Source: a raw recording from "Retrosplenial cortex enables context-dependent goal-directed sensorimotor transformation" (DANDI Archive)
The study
Thirsty head-fixed mice learn to lick for water within 1 s of a 3 ms deflection of one whisker, but only during one of two background noises, which alternate every 20 trials. Licking after a 10 ms tone is always rewarded. The authors ask how context changes the flow of cortical activity from sensation to movement.

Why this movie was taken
It is one of many recordings, not chosen for what it shows. Awake female mouse RD051, left dorsal cortex, widefield through the cleared skull; no single cells. GCaMP6f in layer 2/3 excitatory neurons (line inferred): brighter means more population calcium, but blood volume also alters brightness. One dF/F panel, each pixel's 25th percentile subtracted, -1.4% (black) to +3.9% (white); no haemodynamic, motion or bleaching correction. 200 frames, 0-29.85 s, each averaging 15 raw frames (0.15 s), so faster timing is lost; 0.8 px smoothing, 2x enlargement; pixels 27.8 µm. Pink noise (whisker unrewarded): whisker deflections at 2.9, 10.3 and 19.8 s; no-stimulus trial at 27.3 s; no lick responses; other movements unlisted. Caption: anterior right, lateral up, midline bottom, top right outside the brain; but striped flicker is top left in the supplied frames, so orientation and atlas positions are uncertain.

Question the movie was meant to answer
Does cortical fluorescence change around whisker deflections in the unrewarded context or at other times, and if so where and when?

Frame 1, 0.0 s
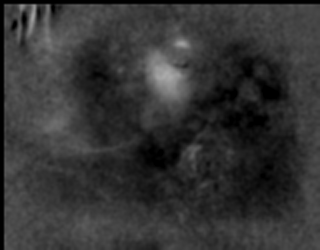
The population being filmed is layer 2/3 excitatory neurons across the left dorsal cortex of an awake mouse. When they spike, calcium enters and GCaMP6f brightens, so each pixel reports the pooled activity of many cells and their processes. Blood absorbs this light too, so vessel dilation can dim the signal. In a related task a whisker deflection excites whisker sensory cortex (wS1, wS2) first, then whisker motor cortex (PMC8285666). In a rewarded context that activity can lead to licking. Here pink noise means the deflection earns nothing, so the test is how far the sensory response travels when the mouse withholds licking.

The captioned orientation is probably right: in a rewarded recording of this mouse, the first signal after a deflection rises at the mapped whisker areas. The striped flicker then lies past the posterior-lateral edge.

No deflection has occurred yet; the first comes at 2.9 s. The cortex is nonetheless not uniformly quiet: one lateral territory, 1-2 mm across, stands roughly 2% above its own low baseline, while neighbouring regions sit near or below theirs. It lies between the approximate whisker and tongue/jaw sensory areas, so activity from unseen whisker or face movement is plausible. The thin curved line is probably a surface vessel, and the paired bright and dark marks beside the patch suggest slight brain movement or blood change there.

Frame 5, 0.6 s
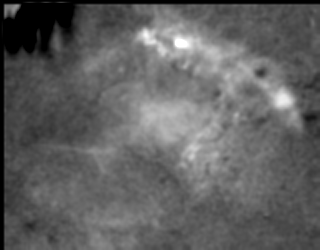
Layer 2/3 populations switch from one local active area to another more than 2 s before any whisker deflection, and a broad brightening follows that is only partly theirs. The first lateral patch has largely faded by 0.15 s and is almost gone by 0.3 s. This speed suits falling spiking and GCaMP6f decay better than slow blood-volume change. At 0.45 s a second patch appears about 1 mm away, toward the midline. By 0.6 s it is broader, and much of the previously dim cortex has brightened too.

The mouse has probably begun a movement: the striped region outside the cortex darkens sharply at 0.45 s. In other work movements recruit wide cortex, but they also brighten calcium-insensitive GFP by about 1% (PMC12119086), and a GFP mouse filmed in this task shows broad rises as fast as this one. The broad rise could therefore be calcium, blood or displacement. Brain displacement could also explain the narrow bright arc along the lateral border and its sharp dark spots, so I would not count that arc as neuronal; the compact patch at 0.45 s is the better candidate.

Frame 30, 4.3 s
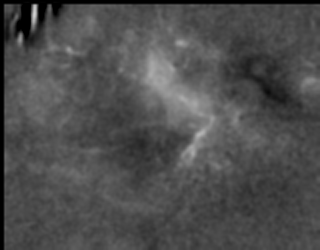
Layer 2/3 excitatory populations produce their strongest event so far before the whisker is touched. At 2.4 s a band about 5 mm long, from lateral to anterior cortex, is bright together with a posterior territory, with dimmer cortex between; the core of the band saturates above +3.9%. The surge has mostly collapsed by 2.7 s, so the deflection at 2.9 s neither caused nor ended it. Spontaneous movement or arousal is the likelier source.

At 3.0-3.15 s, the first full interval after the deflection, the mapped whisker sensory areas wS1 and wS2 rise by about 1% and are back near baseline by 3.3-3.5 s. The timing suits a weak sensory volley, and the mapped whisker motor area stays flat. But no compact focus forms: the rise is part of a broad posterior brightening, changes this large occur about one time in ten without a stimulus, and the lateral arc flares just then. That arc was dark at 1.8 and 2.4 s, so movement or blood change is also likely.

At 3.8 s a patch nearer the midline is active, too late for the first sensory volley, while the site of the earlier band dims along vessel-like lines, possibly delayed vessel dilation. Weaker central activity returns by 4.3 s, and the sharp branching line beside it is probably a vessel.

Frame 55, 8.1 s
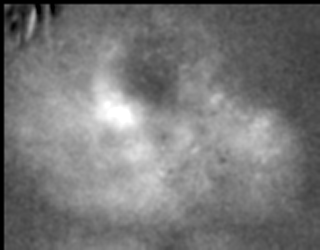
Layer 2/3 populations keep reorganising with no stimulus: the last deflection was seconds ago and the next comes at 10.3 s, so activity of this size need not be whisker-evoked. The first large event peaks at 4.8 s, when the lateral-to-central band that surged at 2.4 s saturates again. Only afterwards, at 5.0 s, does the striped region darken while much of the cortex brightens, so movement may follow or accompany this burst rather than precede it. The bright vessel line could reflect displacement or blood change.

By 6.3 s, about 1.5 s after the burst, its site has fallen below baseline with branching vessels outlined, while posterior cortex stays active. Delayed dilation probably contributes, but recovery by 6.8 s is quick, so reduced spiking may too.

At 7.5 s a large rounded anterior territory is active, along with two lateral foci. By 8.1 s it has weakened, the site of the larger focus is dim, and a focus at the mapped whisker sensory cortex saturates amid broad activity, although nothing has touched the whisker for about 5 s. The stripes are now nearly steady, so gross displacement explains this last sequence poorly; unseen whisking or an internal state change remains possible.

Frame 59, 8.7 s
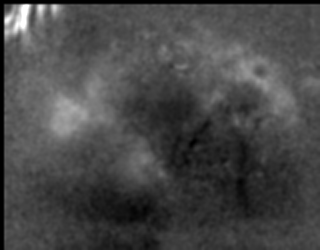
Layer 2/3 populations end their broad active state within about half a second, again without a whisker deflection. The saturated focus at the mapped whisker sensory cortex grows at 8.2 s, then falls to about +2% by 8.4 s and below +1% by 8.6 s, while a weaker focus appears about 2 mm anterior at 8.4 s. That loss is not far from the GCaMP6f limit, so firing probably dropped abruptly. The shift could be activity spreading between connected areas or separate regions recruited in turn; 0.15 s sampling cannot tell.

The striped region darkens at 8.2-8.4 s and is bright by 8.7 s, so the mouse may have moved, and displacement no longer looks negligible. The lateral arc brightens and fades alongside, its sharp dark spot favouring displacement or blood over spiking.

By 8.7 s much of the centre and the anterior cortex falls below baseline, with vessels darkening from 8.6 s. Vessel dilation following the earlier activity probably adds to reduced firing. A discrete posterior patch brightens meanwhile, so local activity probably persists there.

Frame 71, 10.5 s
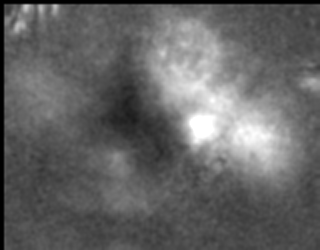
Layer 2/3 neurons produce a strong burst just after the second deflection, but in the wrong place for a first whisker response. The dimming first deepens over 8 mm2 of cortex at 8.9 s. From this low state a compact focus at the mapped whisker sensory cortex climbs to almost +4% at 9.3 s with no stimulus, and broadens at 9.6 s as the stripes turn dark and the lateral arc flares, suggesting movement. That cortex is below baseline by 10.2 s, from reduced firing, vessel dilation or both.

The deflection comes at 10.3 s. By 10.4-10.5 s a compact central focus saturates, a second about 2 mm farther anterior strengthens, and a diffuse lateral territory joins at 10.5 s. The main focus lies more than 2 mm anterior to mapped whisker cortex, nearer the approximate tongue/jaw sensory area, while the whisker sites stay at or below baseline until after 10.5 s. In a related task deflection excites whisker cortex first and orofacial cortex dips (PMC8285666). An unseen face or limb movement, perhaps prompted by the touch, is therefore likelier than a direct sensory volley.

The anterior part was already brightening at 10.2 s, and a weak focus had appeared at nearly the same central site at 9.3 s, so coincidence with ongoing activity is also possible. The arc stays quiet at 10.5 s, so displacement poorly explains the foci.

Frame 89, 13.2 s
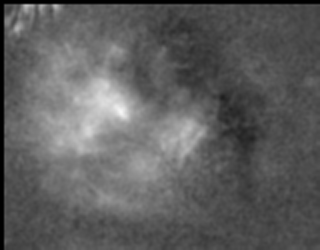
Layer 2/3 activity outlasts the second deflection as repeated surges rather than one decaying sensory response. The mapped whisker sensory cortex lights up only now, reaching about +3% at 10.8 s with a neighbour farther posterior. That is half a second after deflection, too late for the first thalamic volley, so self-generated whisking or spread from active neighbours is likelier. The central focus shrinks by 10.9 s, then from 11.3 s a larger territory including its site saturates.

That surge has collapsed by 11.7 s, leaving patches laterally and posteriorly; the lateral one is strong at 12.0 s. A smaller surge at 12.3 s fragments, and at 12.9 s, 2.6 s after deflection, the central-to-anterior band fires the largest burst of this series, about 11 mm2 with a saturated core. Recurrent internal activity or an unseen movement can evidently recruit the same cortex repeatedly, which weakens any claim that the deflection drove its first burst.

By 13.2 s activity has shifted about 3 mm posteriorly, around whisker cortex, and part of the previously active band is below baseline, probably from reduced firing plus delayed vessel dilation. The stripes stay fairly steady, so displacement is a poor explanation.

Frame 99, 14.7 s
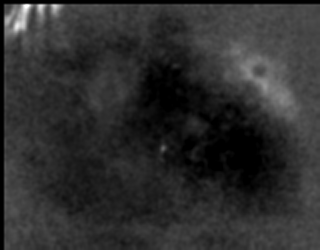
Layer 2/3 populations fire one more intense, stimulus-free burst, then sink into the deepest, widest dimming so far. No deflection falls between 10.3 and 19.8 s. The activity near the stripes mostly fades by 13.5 s, leaving a weak patch; by 13.7 s this site saturates, with a smaller focus about 2 mm away. Near-synchronous recruitment suggests coupled areas, perhaps sharing an internal or movement-related drive. Both have collapsed by 14.0 s, and a weaker curved band nearer the stripes persists until 14.4 s.

By 14.7 s most of the cortex is below baseline, while surrounding areas barely change, arguing against a lamp fluctuation. Falling spiking and blood-volume increase probably combine. Local dilation after the 13.7 s burst fits poorly, because the larger of the darkest zones lies where that burst was weak or absent; delayed dilation from the 12.9 s surge, which did include that zone, or a wider arousal-linked change is possible. The lateral arc flares at 14.4 s although the stripes hardly change, so slight movement may contribute.

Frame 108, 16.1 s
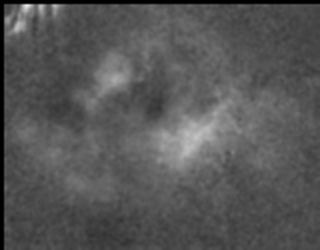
Layer 2/3 populations come out of the widespread dimming piecemeal, again with no deflection. Posterior cortex is back near baseline by 15.0 s, but this is brief: it sinks again to about -1% by 15.5 s, so the dimming moves between regions rather than simply lifting. The darkest anterior zone eases only slightly until 15.5 s, then crosses baseline in a single 0.15 s step at 15.6 s. So quick a return suits resumed firing better than constricting vessels, although blood volume may also be falling.

Within dim cortex, a compact lateral population lights up at 15.2 s and has gone by 15.3 s, quick enough to suggest a brief volley of spiking. The dimming therefore did not mean uniform silence. By 15.6 s a neighbouring lateral focus, the central territory and a separate patch toward the midline are active together. The first and last fade by 15.9 s; by 16.1 s central activity strengthens again, with another focus about 3 mm posterior.

The sharp line through the central territory, probably a vessel, stays bright from 15.3 s as nearby patches change. Reduced blood absorption or slight displacement may add there, although the steadier stripes and faded lateral arc argue against large movement.

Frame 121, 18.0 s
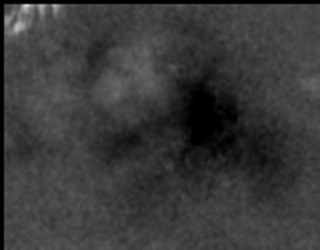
Layer 2/3 populations fire two linked bursts with no deflection, and the same territory then shows the clearest sign yet of a delayed blood-volume response. At 16.4 s central activity has faded while a posterior patch is active. By 16.6 s a lateral-to-anterior territory several millimetres long is bright, close to saturation. It weakens at 16.8 s and fires again at 17.0 s, now with a separate focus at mapped whisker cortex about 2 mm posterior. The stripes darken with this second burst and the lateral arc flares by 17.1 s, so the mouse probably moved. By 17.1 s only weak, broad activity remains.

Dimming starts along a vessel inside the burst territory at 17.3 s, widens by 17.7 s, and is deepest at 17.9-18.0 s, when a core about 1 mm across lies below -1.4% within 3-4 mm2 of dim cortex. Such timing, about a second after the bursts, and outward spread suit vessel dilation, probably with reduced firing. The paired bright and dark edges beside the vessel suggest slight displacement, but the stripes are fairly steady during the later spread.

Elsewhere spiking probably continues: a posterior patch is active at 17.7 s and has faded by 18.0 s.

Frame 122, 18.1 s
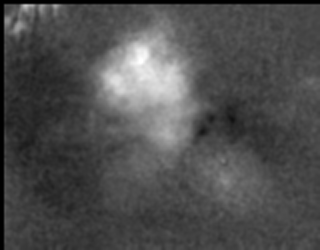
Layer 2/3 populations burst again with no deflection, 1.7 s before the next one. Within a single 0.15 s step, a lateral territory about 2.5 by 3.5 mm, just posterior to the dark zone, goes from a faint glow to strong signal, brightest in two lateral cores. Such an onset suits synchronous spiking, probably spread by recurrent connections or a shared internal or movement-related drive. A weaker population brightens 3-4 mm away, toward the midline and anterior, while posterior cortex dims slightly, so this is not a uniform brightness change. The stripes dim only a little, making displacement a poor main explanation.

The dark zone has shrunk to a few small spots, probably over vessels, after a rise of more than 1% at its centre in the same step. Vessels are unlikely to constrict that fast, so renewed firing probably masks some dilation, and reduced firing likely contributed to the dimming.

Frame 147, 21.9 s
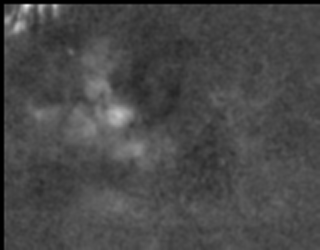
Layer 2/3 neurons in the mapped whisker sensory cortex sustain an intense local response around the third deflection (19.8 s), but it was under way before the touch. The previous burst is gone by 18.8 s, leaving a mild dip within its territory amid weak, broad activity. From 19.2 s a band several millimetres long becomes active, and its core at the whisker site already reads about +3% in the 0.15 s before deflection.

In the first 0.3 s after the deflection that core does not rise; it dips slightly, to about +2.7% at 20.0-20.1 s, while the band around it fades. It then strengthens and saturates at 20.3-20.7 s, roughly half a second after the touch. A direct sensory volley would be earlier and would have decayed sooner, so any evoked response is hidden in ongoing activity, and the later growth probably reflects recurrent firing or unseen whisking. A second focus, about 1.5 mm toward the midline and slightly anterior, joins at 20.9 s and fades after 21.3 s. By 21.9 s the whisker focus is weaker, near +2%, but has not stopped.

In central cortex, a vessel line turns from bright at 19.4 s to thinly dark at 20.7 s, then broadly dark at 21.3 s. With steady stripes, delayed dilation after the band's activity is likely, and it blurs away by 21.9 s.

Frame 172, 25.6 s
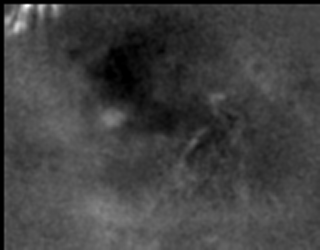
Layer 2/3 neurons at the whisker-cortex focus keep firing long after the deflection at 19.8 s. Its signal never falls below about +1.7% and climbs again by 22.5 s, recruiting a lateral neighbour, with broader activity posteriorly and toward the midline. By 23.1 s those outlying areas have dimmed, but the two foci persist. They merge into one patch at 23.7 s, while posterior cortex beside them falls about 1% below baseline, so local activity and neighbouring dimming coexist. The patch contracts to the central core by 24.4 s and drops away after 25.2 s. GCaMP6f decay cannot sustain this for seconds, so neurons must fire repeatedly. Recurrent excitation or continuing input from unseen whisking is likelier than a prolonged touch response, although whisking in air usually depolarises layer 2/3 neurons only slightly (PMC10860602).

By 25.6 s the focus is faint, and a wide adjoining zone has fallen below -1.4% at its core. Its darkest part only partly overlaps the former peaks, so delayed dilation and reduced firing probably combine. The stripes stay steady, while posterior cortex and cortex toward the midline brighten modestly, arguing against displacement or uniform dimming.

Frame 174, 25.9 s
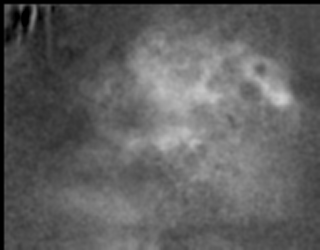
Layer 2/3 populations leave the dimming with another stimulus-free burst, about 6 s after the last deflection. At 25.8 s a lateral strip about 2.5 mm long, just anterior to the dark zone, brightens within one step. By 25.9 s activity is stronger over about 4 mm2 there, extends farther anterior, and a separate central band about 2 mm toward the midline has joined. Sequential recruitment could reflect spread between connected areas or a shared drive reaching them at different times.

The stripes darken and the lateral arc flares only at 25.9 s, so displacement poorly explains the onset but may contribute afterwards. The mouse probably moved; the burst could accompany a movement or its preparation, and part of the broad rise at 25.9 s may be blood or displacement, since a GFP mouse in this task brightens broadly almost as fast.

At 25.8 s the dim zone had also spread posteriorly, over the former whisker-cortex focus, which had gone. Its lifting by 25.9 s is quick for vessels alone, so renewed firing, movement or both probably contribute.

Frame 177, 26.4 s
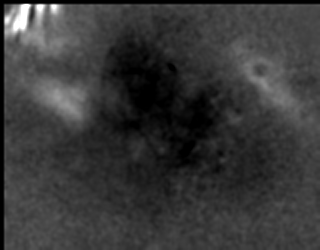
Layer 2/3 populations end their stimulus-free burst within about 0.3 s, and most of the central and lateral cortex then falls well below baseline. The burst is weaker by 26.1 s and mostly gone by 26.3 s, consistent with firing stopping and GCaMP6f decaying. Dimming appears first along the territory's stripe-facing edge, then by 26.4 s deepens past -1.4% in small cores. The burst's calcium may have masked blood volume already raised at 25.6 s, so its end would expose it, with reduced firing adding to the loss. Speed alone cannot separate these, because broad falls about this fast also occur in a GFP mouse filmed in this task, where calcium plays no part.

A population nearer the stripes brightens from 26.3 s as its neighbours darken, so suppression is not cortex-wide. The stripes flip from dark to saturated by 26.3 s and the lateral arc fades, suggesting movement. The same order, with stripes dark then bright, an arc flare, and deep dimming within half a second, occurred at 8.3-8.9 s, and an arc flare also preceded the dimming at 14.7 s. This hints at a recurring movement- or arousal-linked sequence, although displacement may contribute.

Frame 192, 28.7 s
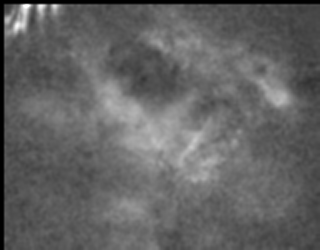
Layer 2/3 populations pass through the deepest dimming of the recording so far and recover in separate bursts around the no-stimulus trial (27.3 s), so none of these needs a whisker deflection. By 26.7 s a zone 3-4 mm across lies at or below -1.4%, within some 14 mm2 of dim cortex, while posterior cortex stays brighter. Steady stripes and the faded lateral arc argue against displacement, leaving reduced firing plus raised blood volume.

From 27.0 s a lateral population fires inside this zone, with patches farther anterior and toward the midline. By 27.3 s the lateral band is gone and much of its site is dark again, staying below -1.4% at 27.6 s. This supports the masking idea: brief calcium rises probably ride on a slower blood-volume dip.

By 27.9 s most dimming has lifted and a focus in central-to-anterior cortex is strong, at nearly the site that fired after the 10.3 s deflection, though nothing was delivered. It fades by 28.1 s, as posterior cortex dips. By 28.7 s that dip has recovered, and moderate activity borders the residual dim zone on its midline side.

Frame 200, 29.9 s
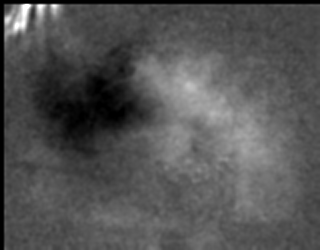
Layer 2/3 populations end the recording with activity and dimming side by side, about 10 s after the last deflection. The compact whisker-cortex population fires once more at 29.1 s, with no touch, as posterior cortex beyond it darkens, then weakens by 29.3 s. Another focus appears about 1.5 mm lateral and anterior at 29.4 s, and by 29.9 s activity forms a band about 3 mm or more long, reaching toward the midline. This could be spread or sequential recruitment.

Posterior cortex brightens at 29.4 s, then falls to -1.4% in places by 29.7 s, including near the 29.1 s focus site. Vessel dilation, unmasked as calcium falls, plus reduced firing is likely. The stripes stay steady, arguing against displacement; the lateral arc flares mainly at 28.8 s.

Overall, no distinct whisker response stands out. Mapped whisker cortex rose about 1% after the 2.9 s deflection, amid a movement-like event; it stayed silent for over 0.3 s after 10.3 s, when cortex more than 2 mm anterior fired; and it was already active before 19.8 s. Comparable or larger bursts occur there and elsewhere without stimuli. Three trials cannot exclude a weak response; internal state or unrecorded movement probably dominates.

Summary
Layer 2/3 excitatory neurons in this awake mouse's dorsal cortex rarely rest. Thalamic input, recurrent connections and internal state probably recruit local populations together, and GCaMP6f reports their pooled calcium. A band from lateral to anterior cortex surged at 2.4 s, before any touch, and similar or wider bursts followed at 4.8, 11.3, 12.9, 16.6-17.0 and 25.9 s. A compact focus at the mapped whisker sensory cortex ignited on its own at 8.1-8.3, 9.3, 17.0 and 29.1 s. Most bursts lost half their peak within about 0.3 s, as expected when spiking stops. By contrast, the whisker focus stayed active from 19.2 to 25.3 s, so its neurons must have spiked repeatedly.

Large territories also sank below baseline (8.9, 14.7, 18.0, 25.6-26.7, 29.7-29.9 s) while other cortex stayed active. Reduced firing and raised blood volume probably combine. A GFP control mouse in the same task shows broad swings of similar size and speed but no compact foci as strong, so the compact bursts are the safest neuronal events.

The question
Fluorescence clearly changes throughout, but no whisker-evoked response is established. Captioned orientation fits the first post-deflection rise at whisker areas in this mouse's rewarded recording, so areas can be named approximately. After the 2.9 s deflection, mapped wS1 and wS2 rose about 1% at 3.0-3.2 s, within a broad brightening that coincided with a movement-like arc flare. After 10.3 s, a compact focus saturated within 0.2 s, but more than 2 mm anterior to wS1, nearer tongue/jaw cortex; wS1 stayed below baseline until about 10.7 s. At 19.8 s the wS1 focus was already near +3%, did not rise for 0.3 s, then saturated. Comparable bursts had no deflection. Three unrewarded trials cannot exclude a weak response, and this movie alone cannot test context.

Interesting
1. The mapped whisker-cortex focus stays above +1.5% for about 6 s, beginning 0.6 s before the third deflection. This could be recurrent excitation or sustained whisking input. Confidence is high that the activity preceded touch, moderate for repeated firing, low for its cause. Whisker video, many aligned trials and thalamic silencing would test it.

2. Deep dimming sometimes follows bursts at the same site: the 16.6-17.0 s burst territory darkens along a vessel from 17.3 s and is darkest at 17.9-18.0 s. Vessel dilation is probable, but the partial mismatch at 14.7 and 25.6 s, and recovery in one 0.15 s step at 18.1 s, suggest firing changes too. Confidence is moderate. Interleaved calcium-independent (about 405 nm) and reflectance imaging would separate blood from calcium; electrode recordings would test for silence.

3. Flares of the lateral arc, probably movement, tend to precede wide dimming: in six of eight the cortical mean dropped below baseline within about a second, most deeply after 8.4, 14.4 and 25.9 s. This could be a movement- or arousal-linked fall in firing, a blood response, or displacement. Confidence is moderate for the order, low for the cause. Face and body video, pupil tracking and motion correction would test it.

